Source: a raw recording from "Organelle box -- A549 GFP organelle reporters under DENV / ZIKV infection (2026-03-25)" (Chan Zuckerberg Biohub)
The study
Live A549 human lung adenocarcinoma cells, each well carrying one GFP-tagged organelle marker, were imaged in 3D every 6 hours on a spinning-disk confocal in four conditions: two uninfected wells, one with dengue virus and one with Zika virus.

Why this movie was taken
It is one of 9 fields from the dengue well (C2) with the chromatin marker; comparison fields come from the Zika well (D2) and uninfected wells (A2, B2). The collection follows organelles and label-free cell appearance over time with and without virus. Left: GFP-tagged H2BC21 (chromatin), maximum projection, possibly not spanning the cells' whole depth, gamma 0.7, fixed contrast; the brightest parts can saturate. Right: one plane of label-free phase reconstructed from brightfield. Four frames, at 0, 6, 12 and 18 h after the first; filming began a few hours after virus was added, exact delay and dose not given. 0.353 µm per pixel. No channel shows which cells are infected. Cells can move, divide or detach unseen between frames. Bleaching, drift and focus are uncorrected. Fields of one well may overlap and are not independent replicates.

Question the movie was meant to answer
In a dengue-exposed well, what happens, if anything, to nuclear number, shape and chromatin pattern, and to the cells in phase, over 18 h?

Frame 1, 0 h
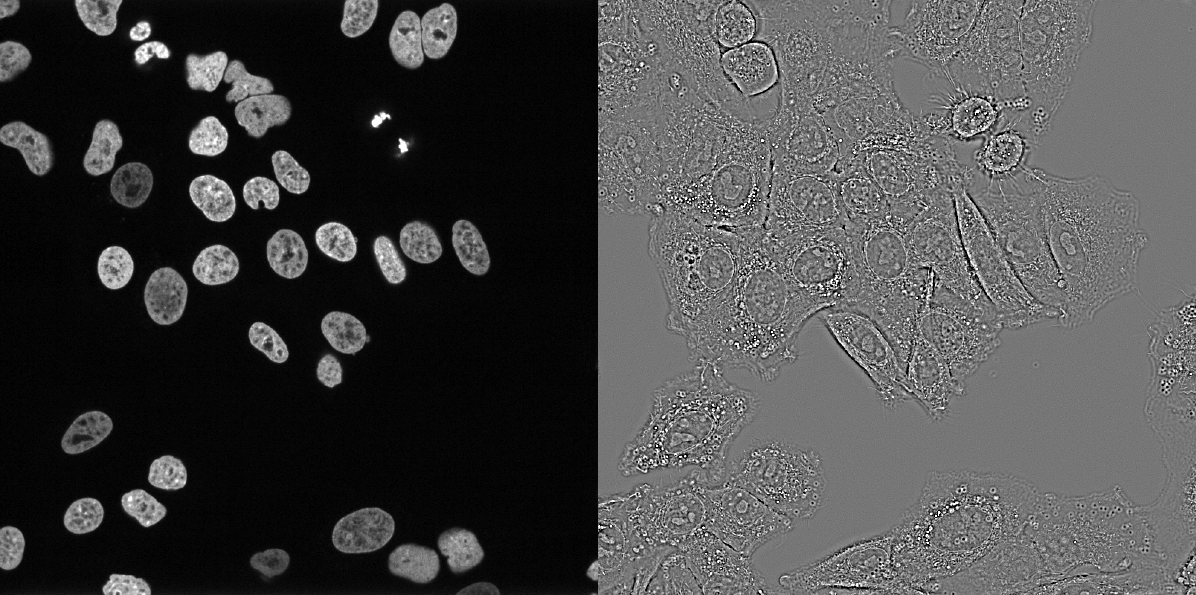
These A549 lung epithelial cells carry GFP on histone H2B, a core part of nucleosomes, so the signal reports where DNA is and how tightly it is packed. Dengue virus is known to replicate its RNA in the cytoplasm, on remodelled ER membranes, though its capsid and NS5 proteins can enter nuclei (PMC11926096). Chromatin changes would therefore probably be indirect, through stress, cell-cycle effects or death. The experiment asks whether such changes emerge over 18 h.

Hours after virus addition, the population still looks largely intact. Flat, spread cells form cohesive islands with thin outer margins and open space between them, and granules, probably vesicles or lipid droplets, cluster around many nuclei. Roughly forty nuclei are mostly smooth ovals in interphase, with textured chromatin and dark gaps that include nucleoli, which exclude most H2B. A few are already lobed or notched, and H2B-GFP levels vary between cells.

The culture is dividing. Two rounded neighbours held to the substrate by fine retraction fibres each contain one compact, intensely bright chromatin plate of about 35 µm², against about 160 µm² for a typical nucleus: probably sister cells in telophase, with cleavage nearly complete. A paired death is a less likely alternative. Two other smooth, rounded neighbours, with small bright nuclei, one curved, are probably daughters slightly further on, decondensing their chromatin. Neither pair shows who is infected, and uninfected cultures divide in the same way.

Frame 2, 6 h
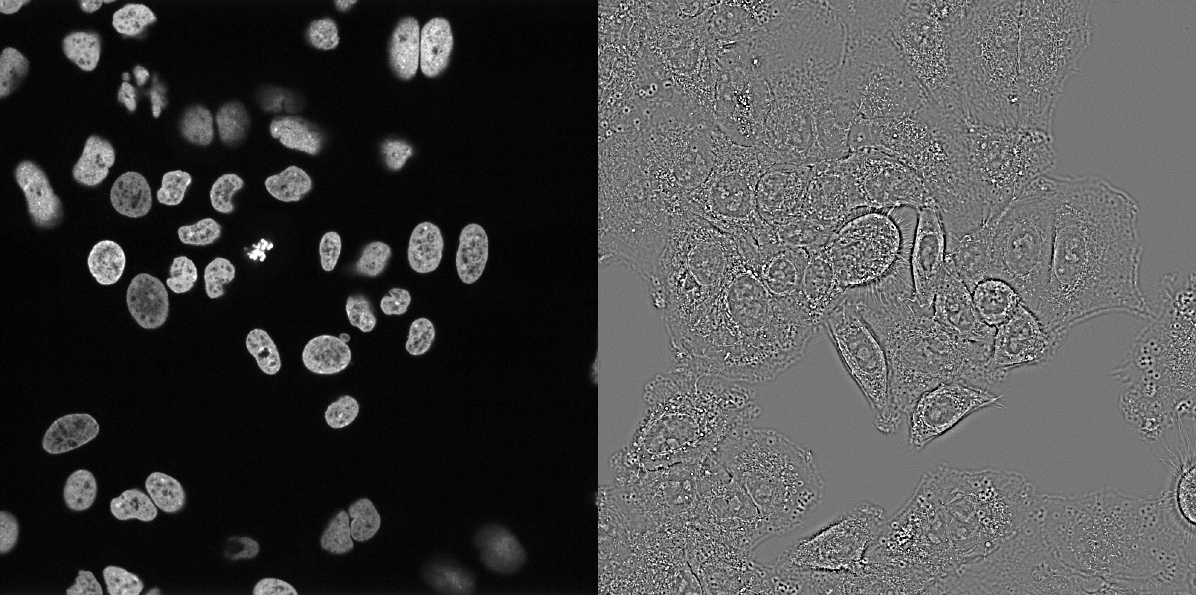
The culture is still cycling, with no sign that dengue exposure has halted division. Mid-island, a cell has rounded up, tethered by fine retraction fibres, and its H2B-GFP has condensed into a knobbly, intensely bright cluster of chromosome arms, probably prometaphase, before alignment. A second rounded cell with long retraction fibres and condensed chromatin fragments is cut by the field's edge and is probably also in mitosis. Just beside the first, two small, notched nuclei facing each other are probably daughters of a division completed unseen. In the lower field, two touching nuclei have replaced one very large one, and their combined H2B-GFP roughly matches its signal, as expected if its chromatin was shared out. Nuclei rise from about 43 to the low fifties, consistent with proliferation, though cells also cross the field's edges.

The fringed telophase pair has respread: flat cells and an ordinary-density nucleus occupy that site, without debris. The smooth neighbours have also flattened.

Near where those smooth neighbours stood, a cluster of separate chromatin pieces could be a multilobed or micronucleated cell after faulty division, or early fragmentation. Several nuclei are blurred, probably from focus, so their smoother chromatin is not evidence of remodelling. Most other nuclei keep their interphase texture and nucleolar gaps.

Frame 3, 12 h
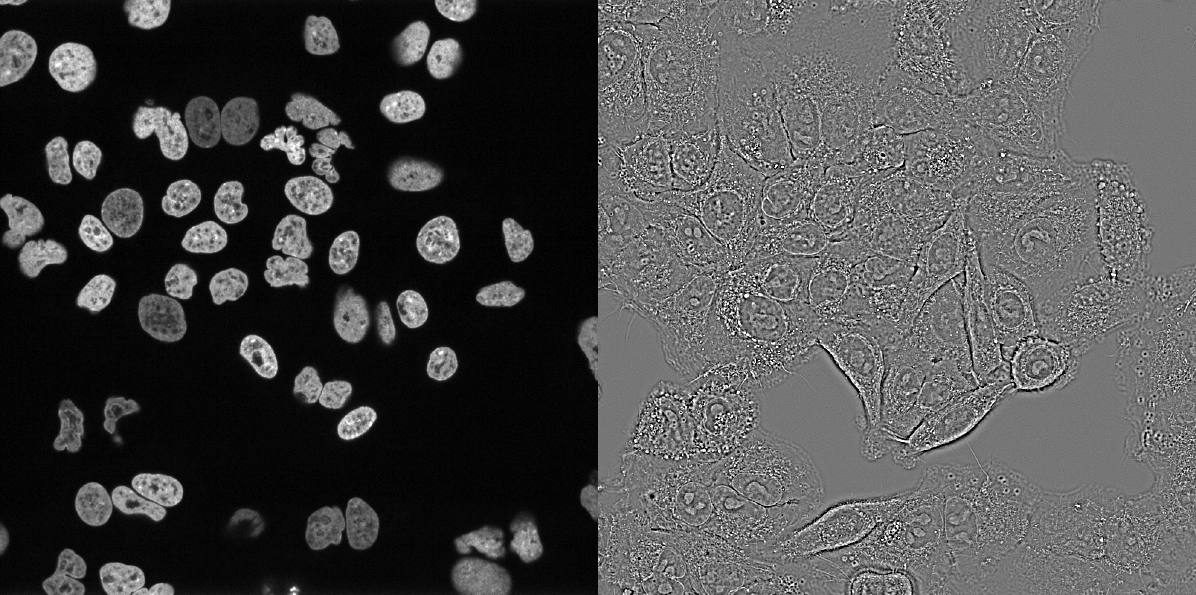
The culture keeps proliferating: just over 60 nuclei or mitotic figures are now visible, up from the low fifties. Where the prometaphase cell stood, two adjacent, lobed nuclei with decondensed chromatin probably represent its daughters. Several large nuclei have apparently also given way to smaller pairs, including the bright round nucleus at the island's left and, less certainly, the large one with a micronucleus. The large pale lower-left nucleus has given way to two equally pale, bent nuclei, one with a small chromatin fragment beside it; their summed H2B-GFP is close to the parent's, which fits a division with uneven segregation. One of two large, blurred nuclei near the lower edge has likewise been replaced by an irregular pair. A rounded cell cut by the lower edge is dented at its middle and holds intensely bright chromatin on both sides of the dent, so it is probably in anaphase or telophase.

Two neighbouring nuclei in the upper island are strikingly multilobed. They could be daughters of faulty chromosome segregation or have only recently rebuilt their envelopes. The fragmented cluster has probably become the bent nucleus nearby, with a faint micronucleus, making early apoptosis less likely.

The previously blurred pale pair now shows normal texture, supporting the focus explanation. Cells remain spread, and cell-free ground has shrunk from about a fifth of the field to about a seventh. Without uninfected fields, the lobing cannot be attributed to dengue.

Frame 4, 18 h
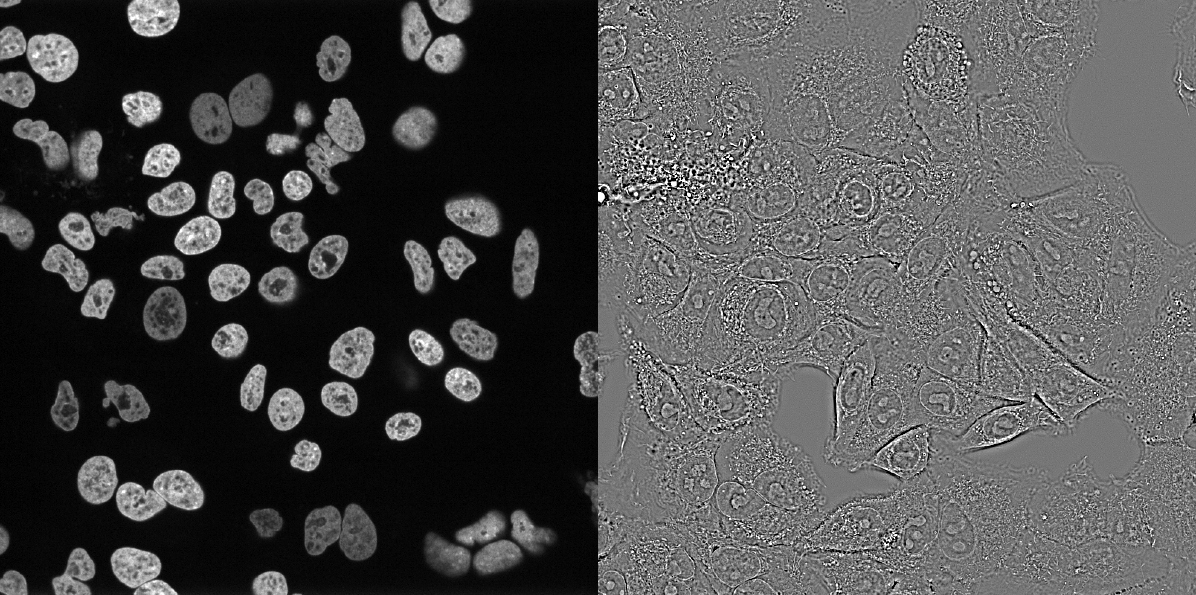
Proliferation still outpaces loss, with roughly 70 nuclei visible (just over 60 at 12 h) and cells spreading until only about 7% of the field is bare, but the first convincing sign of death appears. At the left of the upper island, a mass of high-contrast granules coincides with faint extracellular-looking H2B-GFP specks, probably the remains of a ruptured or apoptotic cell. Beside it, a crumpled nucleus occupies the place of the large pale nucleus, with about half its area and somewhat over half its H2B-GFP signal. It could be that nucleus shrinking, one of its daughters or a neighbour that moved in. Which cell died, and whether it was infected, is unknown.

Near the lower edge, two more nuclei have replaced the remaining large one, making a group of four and suggesting another division. No condensed mitotic figure is caught in this frame.

One strikingly multilobed nucleus persists, making recent envelope reassembly a less likely explanation. Its neighbour has apparently become two bodies joined by a thin chromatin strand, consistent with faulty segregation. A lower-left nucleus still carries micronuclei.

The rounded lower-edge cell has been replaced by spread cells and an interphase nucleus, favouring division over death. Most chromatin retains its interphase texture, and its unevenness within nuclei is about what it was at 0 h, so no population-wide remodelling is evident; attributing the damage to dengue requires uninfected fields.

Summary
These A549 cells kept cycling and spreading. H2B-GFP reports DNA position and compaction: interphase chromatin is textured around nucleolar gaps, and mitotic chromatin is compact and bright. At 0 h, about 43 nuclei lay in cohesive islands, and a rounded, fringed pair with compact chromatin plates was probably in telophase; spread cells without debris occupied its site at 6 h. At 6 h, a mid-island cell was probably in prometaphase; two adjacent, decondensed nuclei near its site at 12 h are its likely daughters. Counts rose to the low fifties, just over 60 and about 70, while bare ground fell from about 26% to 7% of the field. If migration across the field edges balanced, this implies doubling in roughly 25 h, close to a published 22 h for A549 (PMC1368995). A few nuclei were lobed or notched at 0 h; strongly lobed, fragmented and micronucleated ones followed from 6 h, probably through faulty segregation. Only at 18 h did granular debris and stray H2B-GFP specks point to a cell death.

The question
Partly answered. Nuclear number rose from about 43 to 70 (all frames), with mitosis caught at 0, 6 and probably 12 h. Most nuclei kept their oval or notched shape, interphase texture and nucleolar gaps; a minority were strongly lobed or micronucleated, most clearly at 12 and 18 h. In phase, cells stayed spread and granular and filled gaps, with probable death in one area at 18 h. No population-wide chromatin collapse or cell loss occurred. Three uninfected fields of the same experiment grew similarly (about 1.7- to 2.1-fold, against about 1.6 to 1.7 here) and also contained multilobed nuclei, so neither the growth nor the existence of lobed nuclei is specific to dengue; whether lobing is more frequent with virus is unresolved, because the uninfected fields were sparser and few. Infected cells are unmarked and some may be uninfected. In other work, dengue-infected A549 cells still looked like mock-infected ones at 28 h (PMC3966871), so later effects could be missed. Six-hour gaps also hide most divisions and deaths.

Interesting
1. Misshapen nuclei may arise through division. The large, pale lower-left nucleus (0–6 h) apparently gave two bent nuclei at 12 h, with similar total H2B-GFP, one carrying micronuclei at 18 h. This suggests segregation error, with moderate confidence; similar shapes occur without virus. Test: image every 5 minutes with a lamin reporter, comparing infected, bystander and uninfected cells.

2. A large lower-field nucleus at 0 h was apparently replaced by two nuclei that stayed in contact from 6 to 18 h and together started with about the same H2B-GFP. Failed cytokinesis could leave one binucleate cell, but unseparated sister cells are equally plausible; confidence is low. Test: add a membrane marker and follow division.

3. H2B-GFP level may drift within a cell. One dim mid-left nucleus, apparently undivided throughout, kept its area but lost over a third of its signal by 18 h while the population's typical brightness barely fell; another dim nucleus, in the upper left, roughly doubled its signal by 12 h. Changing expression, or cell-cycle growth in the second, is possible; confidence is low because projection and nuclear thickness affect brightness. Test: measure integrated GFP, DNA content and a cell-cycle reporter in tracked lineages.

